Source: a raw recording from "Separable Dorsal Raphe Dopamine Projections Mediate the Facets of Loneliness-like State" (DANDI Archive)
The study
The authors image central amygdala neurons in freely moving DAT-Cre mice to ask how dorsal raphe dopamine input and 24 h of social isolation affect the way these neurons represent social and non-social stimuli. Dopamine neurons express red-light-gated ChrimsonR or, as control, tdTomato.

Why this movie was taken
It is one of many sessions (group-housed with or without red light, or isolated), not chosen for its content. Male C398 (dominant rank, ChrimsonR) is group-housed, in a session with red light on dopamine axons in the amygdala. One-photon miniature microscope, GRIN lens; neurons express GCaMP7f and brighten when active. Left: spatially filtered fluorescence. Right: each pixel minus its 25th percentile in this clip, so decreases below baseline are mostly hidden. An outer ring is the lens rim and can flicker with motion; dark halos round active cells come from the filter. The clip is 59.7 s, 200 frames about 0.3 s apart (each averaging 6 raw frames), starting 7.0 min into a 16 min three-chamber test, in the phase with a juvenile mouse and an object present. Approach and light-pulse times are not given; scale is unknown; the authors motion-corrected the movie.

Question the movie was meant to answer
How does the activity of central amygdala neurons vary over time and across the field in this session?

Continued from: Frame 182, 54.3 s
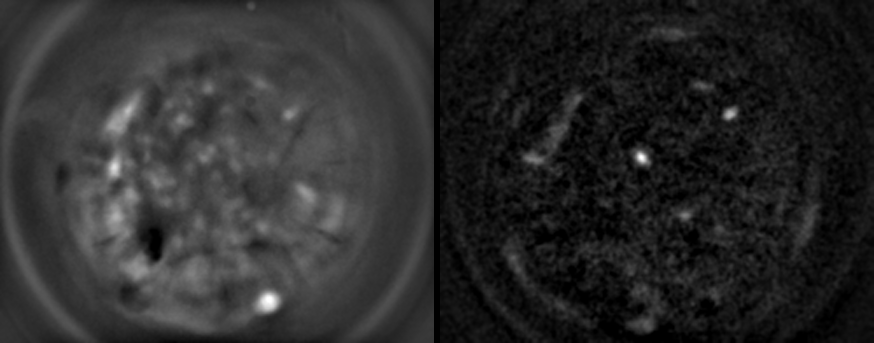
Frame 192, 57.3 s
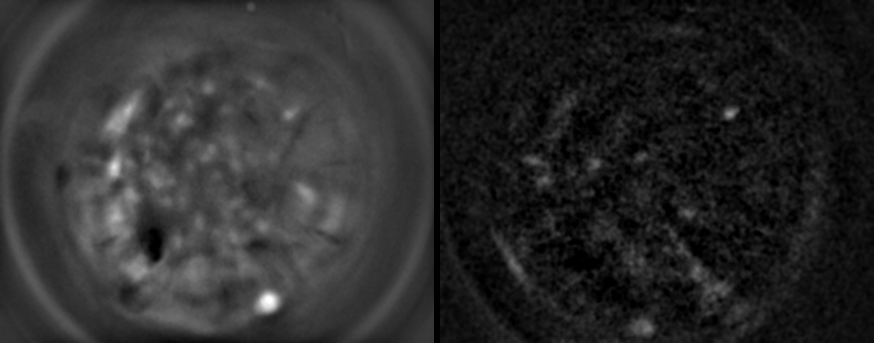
The upper-middle neuron's firing ends soon after its abrupt onset. It dims steadily from 54.3 s, halves in about 1.5 s, is weak by 55.8 s and faint at 57.3 s, so this was probably a short dense burst followed by calcium clearance. As it runs down, the left-of-centre neuron fires its fourth and smallest burst of the clip, after those at 3.3, 27.3 and 42.9 s: it appears by 56.4 s, peaks at 56.7 s and is already weaker at 57.3 s. This time none of its earlier companions clearly joins, so its firing does not depend on the cluster. The central cell stays weakly raised throughout, so the sequence looks staggered rather than like a common drive or a clean handover.

The vessel-side neuron is down to a small remnant, about a sixth of its peak, while its elongated neighbour is lost by about 56.4 s. The opposite-edge streaks weaken as the rim calms, supporting displacement.

A thin line running from below the central cell toward the brightest resting cell emerges by 56.4 s and persists. Calcium in a dendrite is possible, but its diffuse, shifting lower end fits a vessel edge moving or changing calibre at least as well.

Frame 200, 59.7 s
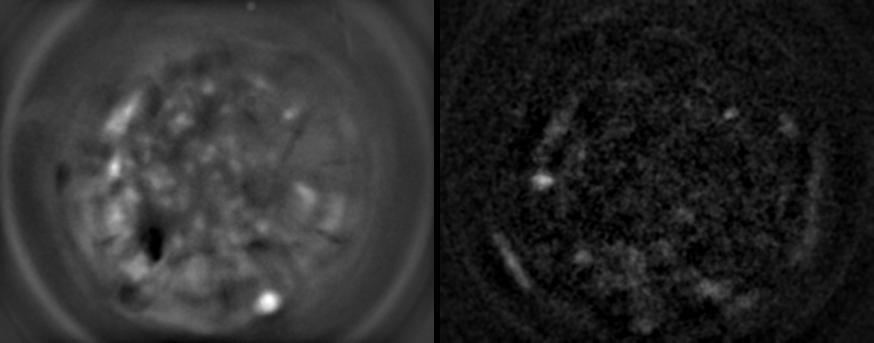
The nucleus ends the clip with its clear firing running down. The left-of-centre neuron loses half its signal by about 58 s, in keeping with a short burst, and the central cell stays weak to 59.4 s before dimming. The vessel-side neuron is at about an eighth of its peak, some 24 s after it began to fire, as expected if its drive waned, its spiking adapted or its calcium cleared slowly.

A compact source beside a bright resting cell at the opposite tissue edge strengthens by 58.2 s and holds to 59.7 s. Its fixed position while nearby streaks vary makes sustained firing plausible, but a small lasting displacement of that bright neighbour could also produce it. The thin line fades by 58.2 s as the rim pattern shifts, favouring a moving vessel over a dendrite. The spot just below the dark body appears only at 59.7 s, so it could be onset or motion.

Across this minute, sparse neurons fired in staggered bursts, a few slow events lasting many seconds and a few loose clusters, and some of the same cells returned; without behaviour or light timing, no cause can be assigned.

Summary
Central amygdala neurons are mostly GABAergic and inhibit one another, and their output helps set approach, avoidance and arousal. Spiking admits calcium, which brightens GCaMP7f. During this minute most visible neurons stayed near rest while a changing minority fired.

Two neighbours began about 0.6 s apart and peaked near 2.5 and 3.3 s. Small events at 5.7 and 9.5 s and stronger bursts at 13.8 and 17.4 s followed. Loose clusters began near 26.4, 33.6 and 42.3 s, with onsets close together but endings unequal, and more cells joined between 35.4 and 37 s. Some neurons came back: the one left of centre fired at 3.3, 27.3, 42.9 and 56.7 s. A neuron beside the thin vessels climbed from 36.0 s to a peak at 39.3 s, then declined smoothly, halving in about 7 s and reaching about an eighth of its peak by 59.7 s. Brief bursts at 48.0, 54.3 and 56.7 s overlapped its decline.

Brief excitation shared by a few cells, followed by cell-specific drive, would explain this pattern, but inputs and inhibition were not measured. Tissue movement imitated activity repeatedly, notably at 8.4, 21.9 and 24.9 s.

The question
Partly. The movie clearly shows that activity is sparse, changes over seconds and is scattered across the field. At 3.3, 13.8, 33.9 and 42.9 s different sets of neurons are active, with partial overlap, and events range from about one second to over 20 s. No field-wide rise or obvious spatial wave appeared, and loose clusters recruited separated cells while neighbours stayed quiet.

The clip cannot link any event to the juvenile, the object or red light, because those times are missing. The baseline subtraction mostly hides decreases, so inhibition is poorly tested. One animal's single minute also cannot show whether dopamine or housing changed this pattern.

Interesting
1. The vessel-side neuron's event was one smooth rise of about 3 s and a decay with a half-time near 7 s, far slower than GCaMP7f (half-decay near 0.3 s in mouse cortex [PMC10060165]) or the fastest bursts here (about 1 s). Its shape gives no sign of repeated bursts, so slow calcium handling after a heavy load or smoothly waning firing could explain it. In a session of the same mouse without red light, what appears to be the same cell gave a similar event, rising for about 5 s and halving in about 9 s, so red light is not required. I am confident in the event, less in cell identity across sessions, and not in the cause. Record such cells in slices, comparing spikes with calcium.

2. Separated neurons began together near 26.4, 33.6 and 42.3 s, and the left-of-centre cell, an upper-middle spot and a lower source were active around both the first and third. Counting compact onsets, they bunched more than chance across the minute, but no single cluster exceeded the chance maximum. Confidence in shared drive is low to moderate. Ask whether the same cells regroup across the whole session.

3. Neighbours often overlapped, as at 3.3 s and at 36.0 s in the upper middle, despite known mutual inhibition. In slices of the lateral central amygdala about 29% of pairs are connected, mostly in one direction, although one cell can halt another's firing [PMC5364643]. Many overlapping neighbours may therefore simply be unconnected. Overlap is fairly secure, but its circuit meaning is not, because calcium outlasts spiking and scattered light can mix signals. Use two-photon imaging with single-cell stimulation or paired recordings.

